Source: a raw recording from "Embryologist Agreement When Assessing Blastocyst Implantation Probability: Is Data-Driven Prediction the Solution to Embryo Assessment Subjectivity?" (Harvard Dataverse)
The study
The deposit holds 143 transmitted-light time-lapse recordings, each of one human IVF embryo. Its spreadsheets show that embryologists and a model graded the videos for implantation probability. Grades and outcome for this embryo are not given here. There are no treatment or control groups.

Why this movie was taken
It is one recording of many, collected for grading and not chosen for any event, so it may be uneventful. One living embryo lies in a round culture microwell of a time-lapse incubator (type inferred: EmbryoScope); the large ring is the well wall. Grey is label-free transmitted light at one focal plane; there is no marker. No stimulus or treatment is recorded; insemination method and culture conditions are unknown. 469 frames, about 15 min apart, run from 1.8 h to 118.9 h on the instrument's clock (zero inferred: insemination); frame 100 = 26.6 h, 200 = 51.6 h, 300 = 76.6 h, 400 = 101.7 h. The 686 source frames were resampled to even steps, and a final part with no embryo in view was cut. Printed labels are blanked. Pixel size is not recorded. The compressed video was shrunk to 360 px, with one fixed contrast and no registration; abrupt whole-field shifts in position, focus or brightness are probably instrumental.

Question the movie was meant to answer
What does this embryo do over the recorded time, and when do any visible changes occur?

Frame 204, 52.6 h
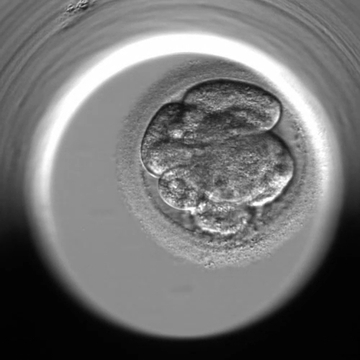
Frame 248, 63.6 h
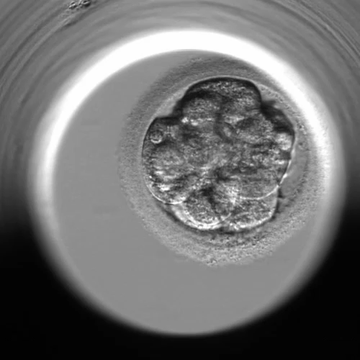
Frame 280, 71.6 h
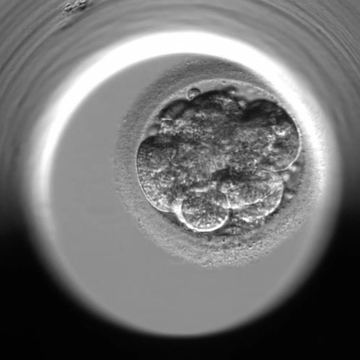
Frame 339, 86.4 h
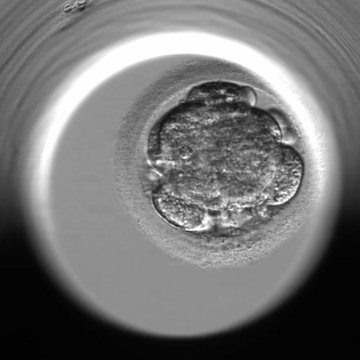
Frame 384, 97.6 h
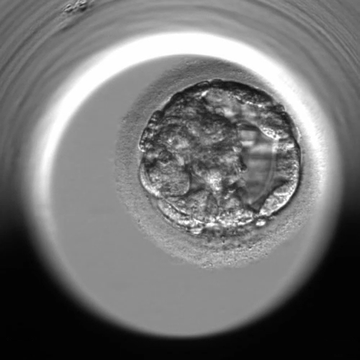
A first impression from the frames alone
Cells seem to merge into a few large lobes, then reappear as small cells. Seen: the embryo has many small bulges at 65.4-71.9 h, but at 75.4 h it shows a few broad, smooth lobes separated by deep clefts. By 78.6 h small rounded cells stand out again. Known: cleavage divides cells without growth, so blastomeres should not enlarge. Inference: groups of cells may briefly adhere and smooth over as local clusters, a regional compaction that relaxes before the clear compaction at 81-86 h. Bright internal boundaries inside the lobes at 75.4 h suit that reading. Blastomere fusion or failed cytokinesis is a less likely alternative, and rolling that brings larger, slower cells into focus could also explain it. The notes used the broad cells as a starting point and did not ask where they came from.

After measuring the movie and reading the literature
Embryo outline turns lobed, then rounded cells reappear
For about three hours before its main compaction, this one human embryo showed four broad lobes, two of which are visibly groups of pressed-together cells, before small rounded cells stood out again; the cause could not be settled from a single focal plane, and cell fusion need not be assumed.

The decisive tests, a focal stack and labels for membranes and nuclei, cannot be run on this one-plane movie. What follows is therefore secure on shape and weak on cause.

Between 71.5 and 78.5 h the embryo's outline does change. Bulges and beads at frames 276-282 give way to four broad lobes at about 287-297, and small rounded cells stand out from 298. Steady brightness and sharpness, no repeated frames and at most 1 px of zona movement exclude a stage or gross focus jump. The single focal plane is another matter: cells moving through it could produce part of this appearance.

It is not one global merging and separation. A cell boundary is visible inside 2 of 4 lobes, top-right and left+bottom. The lower-right lobe looks like one cell, about 54 px at frame 297, near the 58 px expected for a sixteenth of the zygote, though earlier fits were larger. The top-left lobe cannot be told. The one groove measured fills from 68.2 px at frame 284 to 74.2 px at 296 and continues to 77.0 px at 308, so it did not reopen while cells reappeared elsewhere; it retreats only around frame 320. The top cleft opens rather than closes.

The best reading, about even odds, is patchy early adhesion in two lobes, followed by rounding and perhaps division before the main compaction at about 80-86 h. Elongated then paired shapes at 302-304 suggest division, but none was proved. Rolling out of the plane is a strong rival: a blurred dome is replaced by a sharp small cell in one frame. In-plane rotation is small from 286 to 297, -1.3 degrees, by a method that recovers imposed rotations at 70-80%, but that does not test out-of-plane movement. Fusion is unlikely because boundaries remain in the lobes where the inside can be read.

This exact form before whole-embryo compaction was found in 0 of 3 other embryos on sampled frames. All three did lose cell borders and later show clefts or cells again, but after near-complete compaction.

The record does not mention it, and the paper was not found in the open archive. The nearest paper opened, PMC9883889, reports decompaction with re-compaction in 59.8% of 281 morulae and calls compaction a continuum. What remains possibly new is only the separate lobes before compaction, in one embryo. I score it low.

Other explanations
1. Out-of-plane rolling or cells moving through the focal plane: probability about 0.35 as the main cause; probably contributes in any case. For: single focal plane; blurred dome replaced by a sharp small cell in one frame at top-left; more movement at 299-307; lower-right cell lost and regained at 298-303. Against: gradual groove filling. Small in-plane rotation is not evidence against this rival.
2. Single large cells of an asynchronous embryo plus resorbed or moved fragments: about 0.1. For: lower-right ring; top beads vanish at 287-289. Against: internal boundaries in 2 of 4 lobes.
3. Fusion or failed cytokinesis (reverse cleavage): about 0.04. Known in 25.9% of biopsied blastocysts; no border was seen to dissolve into a single cell here, but without membrane label it is not excluded.
4. Stage, gross focus, resampling or compression alone: about 0.01.

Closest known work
Nearest: PMC9883889 (opened). EmbryoScope, every 15 min, 5-7 focal planes. Compaction is loss of visible boundaries between three or more neighbouring blastomeres; decompaction is independent blastomeres seen again after an earlier compaction; decompaction with re-compaction in 59.8% of 281 morulae, 28.5% of those associated with cell division; compaction is a continuum over hours and sometimes days. Same: transient loss of borders, reappearing cells, later compaction. Differs: the passages read do not describe several separate lobes before whole-embryo compaction. That detail, in one embryo, is all that is left as possibly new.
PMC9356443 (opened): reverse cleavage (fusion or failed cytokinesis), not supported here.
PMC5081708 (opened): blastomere fusion right after division in some human embryos; a different event.
PMC10772106 (opened): partially compacted morulae; the passages read do not cover transient lobes.
PMC7571684 (opened): tracking of refractile bodies through the fourth division; a method, not this event.

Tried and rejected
Texture-based outline segmentation (traced the zona). Perivitelline-gap mask (incomplete). Vacuole template tracking (weak outside 293-297, so no landmark evidence on rolling). Edge radius at 195, 210 and 224 degrees (jumps between edges). Circle fits by hand-read points: rough sizes only, inconsistent for lower-right (74, 67.5, 54 px). Groove values before 280 and at 316 are noisy (SD up to 4.1 px) and not used. No automated cell or lobe count.

